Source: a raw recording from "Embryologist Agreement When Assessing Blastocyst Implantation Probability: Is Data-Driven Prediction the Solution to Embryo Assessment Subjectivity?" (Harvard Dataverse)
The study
143 time-lapse recordings, each of one human IVF embryo. The deposit's spreadsheets show that embryologists and a model graded the videos for implantation probability, and that three embryologists gave Gardner scores. There are no treatment or control groups.

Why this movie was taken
It is one recording of the collection, not chosen for any particular event; its grade and outcome are not given. One living embryo lies in a round microwell of a time-lapse incubator (EmbryoScope-type, inferred). Grey is label-free transmitted light at a single focal plane, with no fluorescent marker; the large ring is the wall of the well. There are 479 frames about 15 min apart (slightly uneven), from 1.0 h to 120.8 h on the instrument's clock; frame 100 = 25.9 h, 200 = 50.9 h, 300 = 75.9 h, 400 = 101.1 h. Clock zero is not stated (inferred: insemination). No treatment is recorded; insemination method and culture conditions are unknown. Pixel size is not recorded. Made from a compressed video, shrunk to 360 px, corner labels blanked, no registration; abrupt whole-field changes of position, focus or brightness are probably instrumental.

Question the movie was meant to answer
How does this embryo's appearance change over the recording, and when does each change occur?

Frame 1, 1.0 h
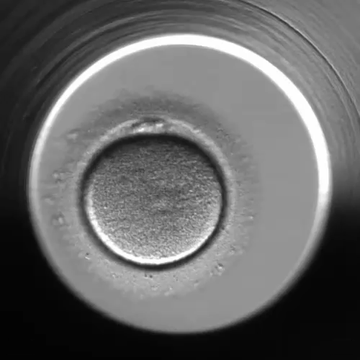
The system is one human egg at the very start of development, a single large cell whose stored maternal mRNAs, proteins and mitochondria must carry it through the first divisions before its own genome takes over, in human embryos mostly around the four- to eight-cell stage. It lies inside the zona pellucida, the glycoprotein coat that holds the later blastomeres together, seen here as a broad, soft band whose outer surface carries small specks, probably leftover corona cells or sperm. In the narrow perivitelline space between coat and cell sits a flattened, irregular body, most likely a polar body; whether it is only the first or the second has also been extruded cannot be told from one focal plane.

The cell is round, undivided and evenly granular, and no pronucleus is visible. That fits the 1.0 h clock if zero is insemination: in other human zygotes, sperm-triggered calcium oscillations drive completion of meiosis II over the first few hours, and pronuclei form later. Fertilization itself is therefore not yet shown by this frame. The recording will test whether and when this cell forms pronuclei, cleaves, compacts and builds a fluid-filled blastocyst, with only label-free refraction and texture to report each step.

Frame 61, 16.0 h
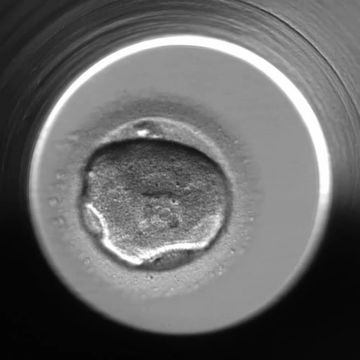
The egg has remodelled its cortex and pulled back from the zona pellucida, but it has not divided. By 3.5 h its surface flattens beneath the presumed polar body and the perivitelline space there widens. By 6 h its opposite side is faceted, and by 7 to 8.5 h concave pockets are well formed; they then change little to 16 h. Activated human eggs commonly shrink slightly and open this space as cortical granules empty and actomyosin contracts. Here the sharp corners between pockets suggest that membrane remains held against the zona while neighbouring stretches withdraw, though material within the pockets could also press inward. The body under the zona changes shape around 3 to 4 h, but a second polar body cannot be resolved.

Inside, a central dark streak appears at about 6 h and persists while the even cytoplasm around it becomes patchy. A small round body appears beside it at about 11.5 h and grows until 16 h, when a second outline lies against it. Each is about a tenth of the cell's width. That is larger than nucleolar precursor bodies, which average about 3 micrometres in other zygotes (PMC4380896), yet smaller than typical pronuclei, so fluid vacuoles fit best. The streak and the paler area beside it could belong to pronuclei, but two clear pronuclei are not visible, so normal fertilization remains unproven.

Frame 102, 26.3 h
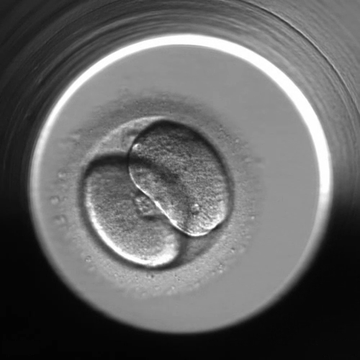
The zygote has completed its first mitosis, splitting its stored cytoplasm into two similar-sized blastomeres without net growth. It keeps its pockets until 20.0 h, then rounds up within about 15 minutes and loses its central streak and most internal outlines by 20.5 h. This fits mitotic entry, with nuclear envelopes breaking down and the cortex remodelling, though pronuclear breakdown is inferred. From about 21 h the cell flattens on the side opposite the presumed polar body, and by 22.8 h beside that body too. By 23.1 h a boundary between these sides divides it, so they were probably early furrow sites, where an actomyosin ring constricts the cell. The nearly three hours from rounding to cleavage are close to the 2.4 to 2.6 h reported from pronuclear fading to two cells in other human embryos (PMC4074839), which supports the inference.

One small round body outlasts the rounding and passes into the upper-right blastomere, as a vacuole or similar inclusion would and a pronucleus would not. From about 24 h a round outline appears near the contact in the lower-left blastomere, and by 26.3 h it is a cluster of small outlines, possibly a re-forming nucleus or several nuclei, or vacuoles. The timing suits a fertilized egg, but cleavage alone cannot exclude parthenogenetic activation.

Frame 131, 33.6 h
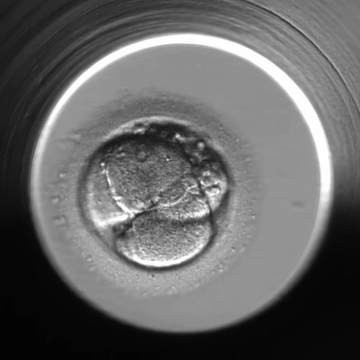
The embryo has left the two-cell stage, its two sisters dividing within about half an hour of each other. From 27.6 to 31.1 h the sisters overlap more and stay undivided, probably through interphase and DNA replication. By 31.6 h the clustered texture near their contact has gone, and by 32.3 h they have pulled into smoother ovals with less overlap. This suits mitotic rounding and nuclear envelope breakdown, and modestly favours nuclei over vacuoles for those outlines, although organelles gathered around nuclei would also fit. The single round inclusion in the upper-right sister does not dissolve at this point, which sets it apart from nuclei.

The upper-right sister furrows and blebs first, at 33.1 h, and is two lobes by 33.3 h. The lower-left sister follows by 33.6 h, so the embryo is then probably at four cells, with overlap hiding the exact count. Small rounded bodies, absent at 32.3 h, now crowd under the zona where the upper-right sister lay. They are probably blebs of the contracting cortex, pushed out during cytokinesis; some may pinch off as fragments, which in other human embryos can carry chromosomes. About ten hours at two cells argues against an immediate direct cleavage and matches the second cycle of other human embryos (PMC4074839).

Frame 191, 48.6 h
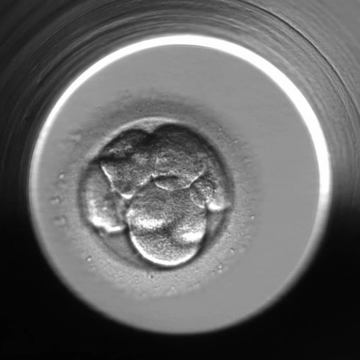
The embryo has passed through a long, quiet interphase at about four cells and has now begun its third round of cleavage. From 36.1 to 46.1 h the main blastomeres keep their contacts, settling only slightly. This pause would allow DNA replication, and in other human embryos the major wave of genome activation starts around here, which this view cannot report. From 47.4 h the cells shift and perivitelline space opens beside the lower group. The upper blastomere then lengthens and is notched by 47.9 h and is two rounded daughters by 48.1 h. The left cell becomes ragged and blebbed at 48.4 to 48.6 h, probably dividing next. The large lower oval still looks whole, so the round is under way but not finished, and overlap prevents a firm count.

The crowd of small bodies thins by 38.6 h, leaving mainly one or two larger ones at the side by 46.1 h. Many were probably attached blebs that retracted, though fusion, resorption or movement out of focus remain possible. The round inclusion seen since the one-cell stage lies in the upper blastomere, joined by a smaller outline at 46.1 h. Having passed through two mitoses, it is probably a vacuole rather than a nucleus or nucleolus.

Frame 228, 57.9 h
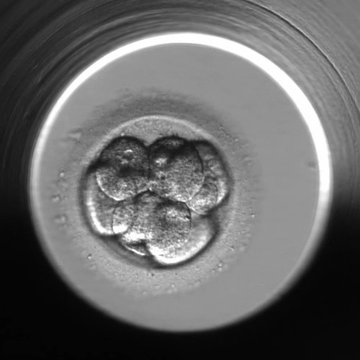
The embryo has finished most or all of its third cleavage round and entered another interphase at roughly eight cells. The two upper daughters settle against each other, with a straight contact by 49.1 h. The left cell smooths again by 48.9 h. The large lower oval stays whole to 49.4 h, throws out blebs along its lower edge at 49.6 h, and by 49.9 h overlapping smaller outlines replace it; a rounded lower-right cell is clear by 50.4 h. Since the upper blastomere divided near 48 h, the visible divisions fall within about two hours, so these cells still share a similar cycle length. I trace about seven or eight cell-like outlines, but overlap prevents a firm count.

From 51.6 to 57.9 h these cells mostly hold their places, probably while replicating DNA. The upper-left blastomere has inherited the small round inclusion of its mother, seen again from 49.1 h onward, which keeps a vacuole the best reading. The round body on the right looks wider by 56.4 h; flattening or a focus shift is likelier than growth, and it may be a small blastomere rather than a fragment. Deep clefts and distinct borders show that compaction has not begun.

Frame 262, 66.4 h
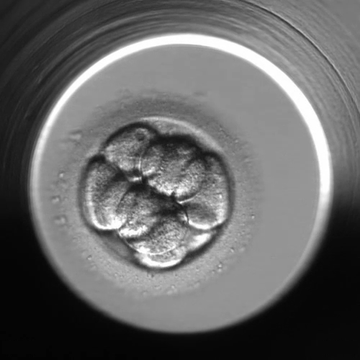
The embryo stays quiet as a roughly eight-cell group until about 60.6 h, then its blastomeres rearrange, and some may be entering a fourth round of cleavage. The upper-left blastomere moves toward the zona from about 61 to 62 h and looks more compact and rounded by 63.7 h. By 64.9 h new curved borders cross the neighbouring upper mass. The right-hand cell spreads along the zona, and dark clefts open through the middle of the embryo. The sharpest change falls between 66.2 and 66.4 h, when the broad, smooth lower-right outline gives way to smaller ones. Mitotic rounding and furrowing, with neighbours sliding into the freed space, would explain this, but cell movement alone could explain much of it and overlap still prevents a count.

The small round outline in the upper-left blastomere persists throughout and ends close to the outer cortex, so an inherited vacuole remains likelier than a nucleus. Some cells fit more closely against the zona, yet deep clefts remain between blastomeres, so this is not yet convincing compaction.

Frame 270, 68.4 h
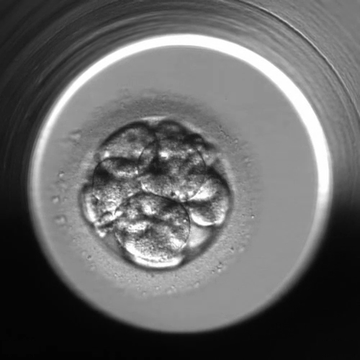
The embryo is now clearly in its fourth cleavage round, with several blastomeres dividing within about an hour. Until 67.4 h the left and right cells remain broad and smooth, while a small lens-shaped profile appears beside the right cell, perhaps an emerging daughter or an overlap. At 67.7 h the left cell abruptly gives way to a smaller rounded one, with blebs along its edge at 67.9 h. By 68.2 h further outlines lie above it and another cell edge appears under the zona at the top. The right cell shows a cleft between two lobes by 68.4 h. The close timing suggests these cells still share a similar cycle length.

Small bodies gather beside the left group by 68.2 h, probably cortical blebs or fragments, as in the second round. The upper-left blastomere has not divided, and its round inclusion loses contrast but stays in the same place near the outer cortex throughout, as a vacuole drifting slightly out of focus would. More than eight cells seem likely, but compaction has not begun.

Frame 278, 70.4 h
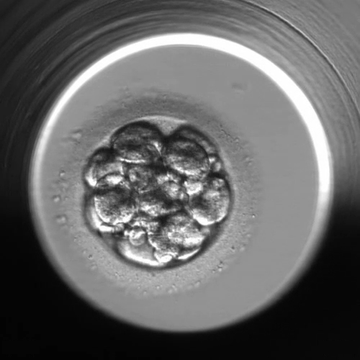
The embryo is completing much of its fourth cleavage round, with the remaining large blastomeres dividing one after another. The upper-left cell stays broad until 69.2 h, still carrying its faint round inclusion, breaks into an irregular, blebbing cluster by 69.4 h, and is replaced by smaller rounded cells by 70.2 h. The large lower cell keeps its smooth outline until 69.7 h; it breaks up at 69.9 h, and by 70.2 h only a smaller, scalloped cell is in focus there. Cleavage, with daughters moving inward or out of focus, explains this better than movement alone. The pale, smooth-edged area below it is another blastomere, pressed along the zona since about 67 h and partly hidden until now.

Small vesicles gather around the lower cell by 70.4 h. Contractile cortex probably pushes them out as blebs during division, though some may be detached fragments.

I trace roughly ten or more cell-like outlines, with others probably hidden. Rounded surfaces and the deep upper cleft show that the cells have not compacted.

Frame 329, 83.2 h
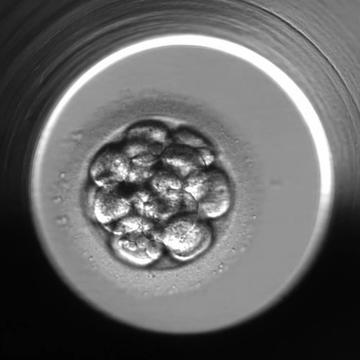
The embryo has finished its fourth cleavage round and rests in a long interphase at roughly a dozen or more cells, the stage when adhesion would be expected to build. By 72.7 h the lower-right cell has relaxed from its scalloped shape into a smooth oval and most vesicles around it have gone, which favours blebs reabsorbed as the cortex softened after cytokinesis. A few small rounded bodies persist over or inside the pale cell at the lower left, so these may be true fragments or vacuoles.

From 72.7 to 81.2 h the outer cells mostly hold position while inner contacts shift slightly. By 83.2 h the upper-left cells have rearranged and a dark gap lies beside them, perhaps from renewed division or movement. E-cadherin-based adhesion and cortical tension drive compaction in other mammalian embryos, but the deep clefts and separate outlines here show that it has not visibly begun.

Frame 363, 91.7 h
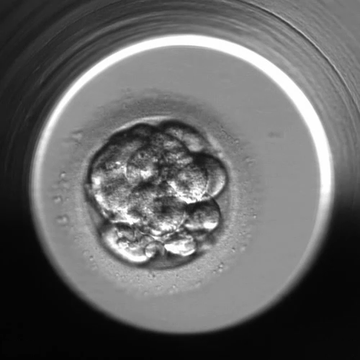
The embryo divides a little further and then seems to begin compacting on its left side, leaving several cells outside. From 83.2 to 86.2 h the blastomeres stay scalloped. At 86.5 h the cells at the top bleb and break up, and by 87.5 h smaller rounded cells lie in their place, so some of them probably divided. By 89.0 h the clefts between the upper-left cells have become shallow. By 91.7 h the left side has a smooth, continuous outline in which individual borders are hard to trace. This suits blastomeres flattening against one another as actomyosin tension rises at their outer surfaces and E-cadherin contacts widen, a mechanism known from other mammalian embryos but not reported here; a few large, closely fitted cells could look similar.

The right and lower cells remain rounded outside this mass, including the lower-left cell with its persistent small bodies. They may join later or stay excluded. The large lower-right cell rounds up at 91.2 h, blebs at 91.5 h and gives way to smaller profiles by 91.7 h, so it probably divided. Any compaction is therefore partial and overlaps with continuing cleavage. No blastocoel is visible.

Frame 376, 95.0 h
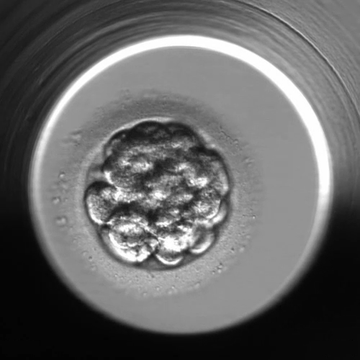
The embryo has gone through a fast wave of cleavage, probably its fifth round, and the partial compaction on its left side has been undone. The left mass stays smooth until 93.2 h and beyond on its upper part, while the right-hand cells change first: smaller profiles appear there by 92.7 h, with a blebby cluster by 93.2 h, as dividing cells made earlier. By 94.0 h the left side has broken into lobes, with a distinct rounded cell beside the zona. By 95.0 h many small, rounded cells form a scalloped outline, and fluid-filled space has opened above that left cell.

Mitotic rounding raises cortical tension and can loosen contacts, which would explain this reversal, though cells shifting or the embryo rolling through focus could contribute. Such reversals are common: in one time-lapse series about 60% of human morulae decompacted and compacted again at least once, and over a quarter of those did so with further cell division (PMC9883889). The compaction here was either transient in this sense, or the smooth mass was a few large, closely fitted cells before division.

The small bodies at the lower left stay visible to 94.0 h, then become hard to distinguish. No blastocoel is visible.

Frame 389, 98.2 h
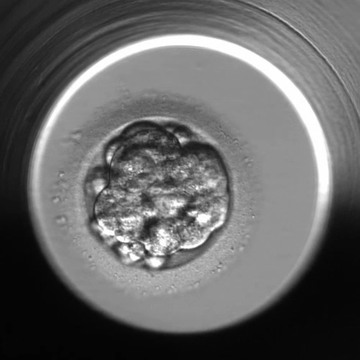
The embryo is now compacting across most of its surface, more convincingly than in the partial episode at 91.7 h. Until 96.0 h the new daughters remain rounded, with dark clefts meeting near the centre. From 96.7 h the right-hand cells merge into a smooth outer contour, and by 98.2 h the left notch is shallower, internal borders are hard to trace and perivitelline space has widened below. With mitotic rounding probably over, cells can spread their contacts again; outer actomyosin tension and E-cadherin adhesion would draw them together, as known from other mammalian embryos.

Some material is left outside. Small bodies cluster at the lower left from 95.5 h, so those I lost at 95.0 h were probably hidden or out of focus. Others lie at the left and upper right by 98.2 h. They are probably fragments or small excluded cells. An upper lobe still overlaps the main mass behind a sharp notch, so compaction is incomplete. The bright internal patches lack a clear cavity boundary, so I see no blastocoel.

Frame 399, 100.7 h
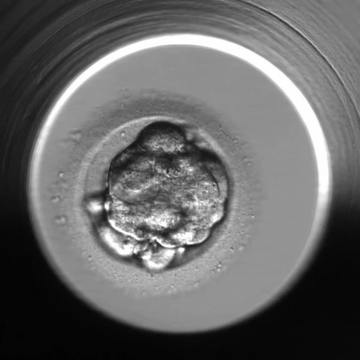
The embryo is tightening into a morula, and this time the compaction is holding. The dark clefts between its central cells fade between 98.7 and 100.0 h, and the left notch fills by 100.7 h. The left flank also pulls away from the zona, so the perivitelline space there widens. Spreading contacts and outer-surface tension would close the gaps without needing any loss of cell volume, though some fluid loss cannot be excluded.

The upper lobe does not flatten in. It narrows to a rounded cap by 99.5 h, probably one or a few cells not yet drawn in. Small bodies stay outside at the lower left, and another stands clear at the left by 100.2 h, so compaction leaves this material behind.

From 100.0 h a smooth curved outline persists inside the left half, with a thin arc just inside the right margin. These could be edges of flattened cells or early fluid pockets. The interior of the left outline is still granular, so I would not yet call it a blastocoel.

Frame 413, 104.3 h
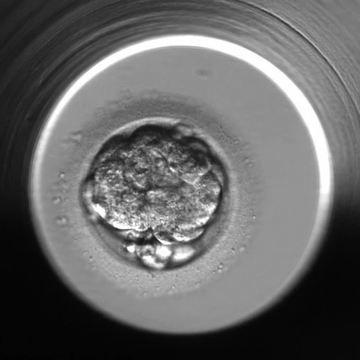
The morula draws in its upper lobe and then spreads back toward the zona, possibly beginning to cavitate, though no cavity is visible. Between 100.7 and 102.0 h the cap broadens and joins the main mass, as widening contacts and surface tension would predict. At 102.5 h a separate rounded lobe bulges at the upper left. It enlarges to 103.8 h and blends into the left flank by 104.3 h, filling most of the perivitelline space there and crowding the small body against the zona.

Division of outer cells, or local relaxation of compaction, could produce this bulge. Sodium-driven water entry behind sealed junctions, known from other mammalian embryos, could also swell the embryo, but part of the widening may be rearrangement. New curved borders in the upper interior by 103.8 h could be cell edges or small fluid pockets.

The left internal outline fades by 102.5 h, so it was probably a cell edge or transient pocket rather than a lasting cavity. The lower cluster of bodies stays excluded.

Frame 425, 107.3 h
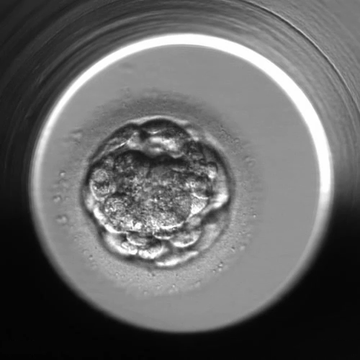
The morula has probably begun cavitating, with a fluid space opening under its upper surface as outer cells separate from the granular mass below. The upper contour breaks into lobes by 105.3 h, with a small bright pocket between them. From 106.3 h this pocket widens, and by 107.3 h a thin, arched layer spans a pale gap above a dark, scalloped inner border. In other mammalian embryos, outer cells pump sodium inward and water follows, held in by tight junctions, while fluid pressure pulls cell contacts apart. The arched layer would then be early trophectoderm, though a clear, excluded cell lying over the mass could look similar.

Clear lobes appear along the right side at 105.3 h, and the perivitelline space is mostly filled by 107.3 h. The lower bodies now look flattened along the zona, perhaps pressed by the swelling embryo. Some lobes may be blebs or fragments. The large central mass still looks solid, so it is too early to tell an inner cell mass apart.

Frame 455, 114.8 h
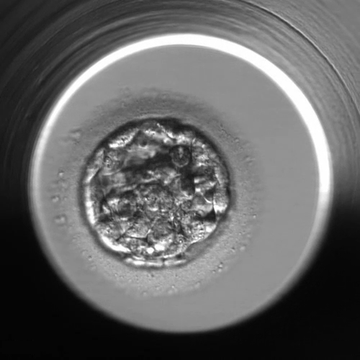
The embryo now builds a more convincing blastocoel, after its first attempt fails to hold. The pale gap beneath the upper arch narrows by 108.5 h and is lost by 109.8 h, while the embryo draws away from the zona at the lower right. It widens by 111.0 h, pulls back by 112.3 h and widens again from 113.5 h. Small early cavities elsewhere leak or collapse when fluid pressure exceeds the junctional seal or cells contract or divide, so my call at 107.3 h was either a short-lived pocket or a cleft beside an excluded cell.

By 113.5 h dark pockets open on the left, and by 114.8 h a broad, irregular space lies in the upper half, bounded by a thin outer layer that is probably early trophectoderm. Pockets merging under continued ion-driven water entry would explain this. A small rounded cell or fragment appears within or over the space. Angular borders now cross the lower mass, perhaps trophectoderm seen face-on, so no inner cell mass is distinct. The excluded bodies are pressed against the zona below.

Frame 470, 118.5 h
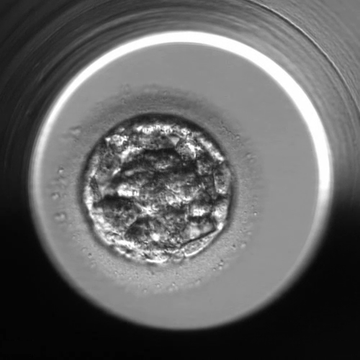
The early blastocyst swells enough to stretch its zona, loses its cavity within about half an hour and then refills over hours, so its outer epithelium can hold fluid but not yet reliably. From 114.8 to 115.5 h the upper space stays open beside a clear, thin-bordered cell on the left, and the outline inside the zona widens to two or three percent above its earlier diameter. By 116.0 h the space has closed over a dense granular mass, the outline is back to its earlier size and the embryo has shrunk away from the zona at the lower right. Leakage through a junction, perhaps where an outer cell divides or contracts, would explain so fast a loss, though no breach is visible.

Refilling comes in steps. Clear pockets reappear at the upper left by 116.5 to 116.8 h, shrink again by 117.0 to 117.3 h, and growth is steady only from about 118 h. A pale, lens-shaped cell or pocket spreads along the lower-right zona. By 118.5 h the embryo fills that gap again and is nearly back to its size before the collapse, with a rim of probable trophectoderm around a still crowded interior. Continued ion pumping, with water following, probably drives this recovery. Dark clefts suggest several small spaces rather than one cavity, and no inner cell mass is distinct. The excluded bodies below are now hard to separate from the rim.

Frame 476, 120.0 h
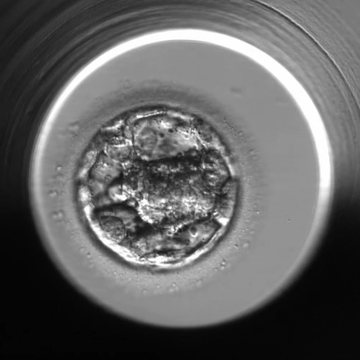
The blastocyst is re-expanding steadily, and it now presses hard enough on the zona pellucida to thin it. Its diameter grows by about 7 to 8 percent in an hour and a half, roughly a quarter in volume if it is near spherical. The zona's inner face moves outward while specks on its outer surface shift much less. Ion-driven water entry would supply this pressure, so the outer epithelium has probably resealed after the collapse near 116.0 h.

A pale space opens under the upper rim at 119.0 h and widens in every frame to 120.0 h, while clear compartments enlarge at the left and below. Thin, straight borders and rounded outlines, one containing small dots, lie in or over these spaces. They probably belong to stretched trophectoderm cells and their nuclei seen face-on, though loose cells are possible.

A dense granular mass now stands apart in the middle. It could be the inner cell mass attached above or below focus, but poorly integrated cells or cellular strands spanning the cavity could look similar.

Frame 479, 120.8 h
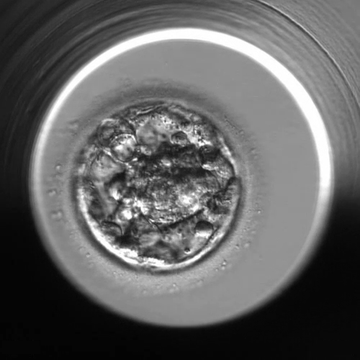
The blastocyst keeps expanding to the end of the recording, at nearly the same pace as before, while its interior keeps rearranging. Its diameter grows by almost another 3 percent in 45 minutes and ends about 13 percent above its size just after the collapse, close to half as much again in volume if it is near spherical. It stays pressed against a thinned zona pellucida, so fluid entry still outruns leakage and the outer epithelium is sealing well, with no repeat of the collapse near 116.0 h and no hatching.

Inside, the pale upper space becomes smaller and more crowded as the central mass's upper border moves into it, while clear space widens at the left. From 120.3 h a smooth, rounded, refractile body stands out at the lower right and persists, and by 120.8 h two rounded bodies lie together at the upper left. They could be rounded trophectoderm cells, blebs, vacuoles or loose cells; death and division cannot be separated here. The dotted lower-left outline loses its clear form by 120.3 h, so my nuclear reading of it is weaker.

The granular mass persists, but its edges are less distinct. Several compartments still surround it, so neither one unified blastocoel nor a definite inner cell mass is established.

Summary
A human egg runs on maternal stores, divides inside the zona pellucida without net growth, then joins its cells into an epithelium that pumps fluid. Here the cell drew back from the zona in pockets (6 to 20 h), rounded up at about 20.3 h and cleaved by 23.1 h. Later rounds gave about four cells by 33.6 h, about eight by about 50 h, and more than ten by 70.4 h, with long quiet interphases between them. Partial smoothing at 91.7 h reversed during another cleavage wave (91.5 to 95.0 h). The embryo then compacted between 96.7 and 100.7 h, leaving small bodies outside. From about 106 h fluid spaces opened and closed repeatedly, including a fast collapse between 115.5 and 116.0 h. The embryo refilled, thinned the zona by 120.0 h and was still expanding at 120.8 h without hatching. Cell adhesion, cortical tension and ion-driven water entry probably drove the later steps, but no molecule was imaged.

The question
The movie answers the question partly. It shows clearly a single cell (1.0 h), first cleavage (between 22.8 and 23.1 h), second cleavage (33.1 to 33.6 h), a roughly eight-cell embryo (57.9 h), a compacted morula with material left outside (100.7 to 104.3 h) and an expanding embryo against a thinned zona (120.0 to 120.8 h). The third round (about 48 to 50 h), the fourth (about 66 to 70 h) and the collapse (115.5 to 116.0 h) are also well timed. Less certain are the exact cell counts after the two-cell stage, because cells overlap, and the start of cavitation, placed between 106 and 114.8 h. Two clear pronuclei and a definite inner cell mass were never established. Clock zero is inferred, so absolute ages are provisional.

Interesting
Compaction seemed to begin at 91.7 h, then reversed as cells rounded and divided by 95.0 h. Mitotic rounding may override adhesion; such reversals are common in other human morulae (PMC9883889). I am moderately sure of the reversal, less of its cause, because large, closely fitted cells could look compacted. Three-dimensional imaging with membrane, chromatin and E-cadherin markers would test it.

Fluid spaces were lost near 109.8, 112.3 and 116.0 h, the last within about half an hour. It took nearly three hours to regain that size. Junctions may leak while outer cells divide or contract. I am confident of the last collapse, because the stretched outline shrank back too, but the earlier ones could be clefts closing. Faster imaging with a tracer in the medium and a junction marker could locate leaks.

Small bodies at the lower left recur from about 70 h and stay outside the morula at 104.3 h. They could be fragments or excluded cells, perhaps chromosomally abnormal. Their exclusion is clear, their identity is not. DNA staining, then sequencing them against the main embryo, would decide.

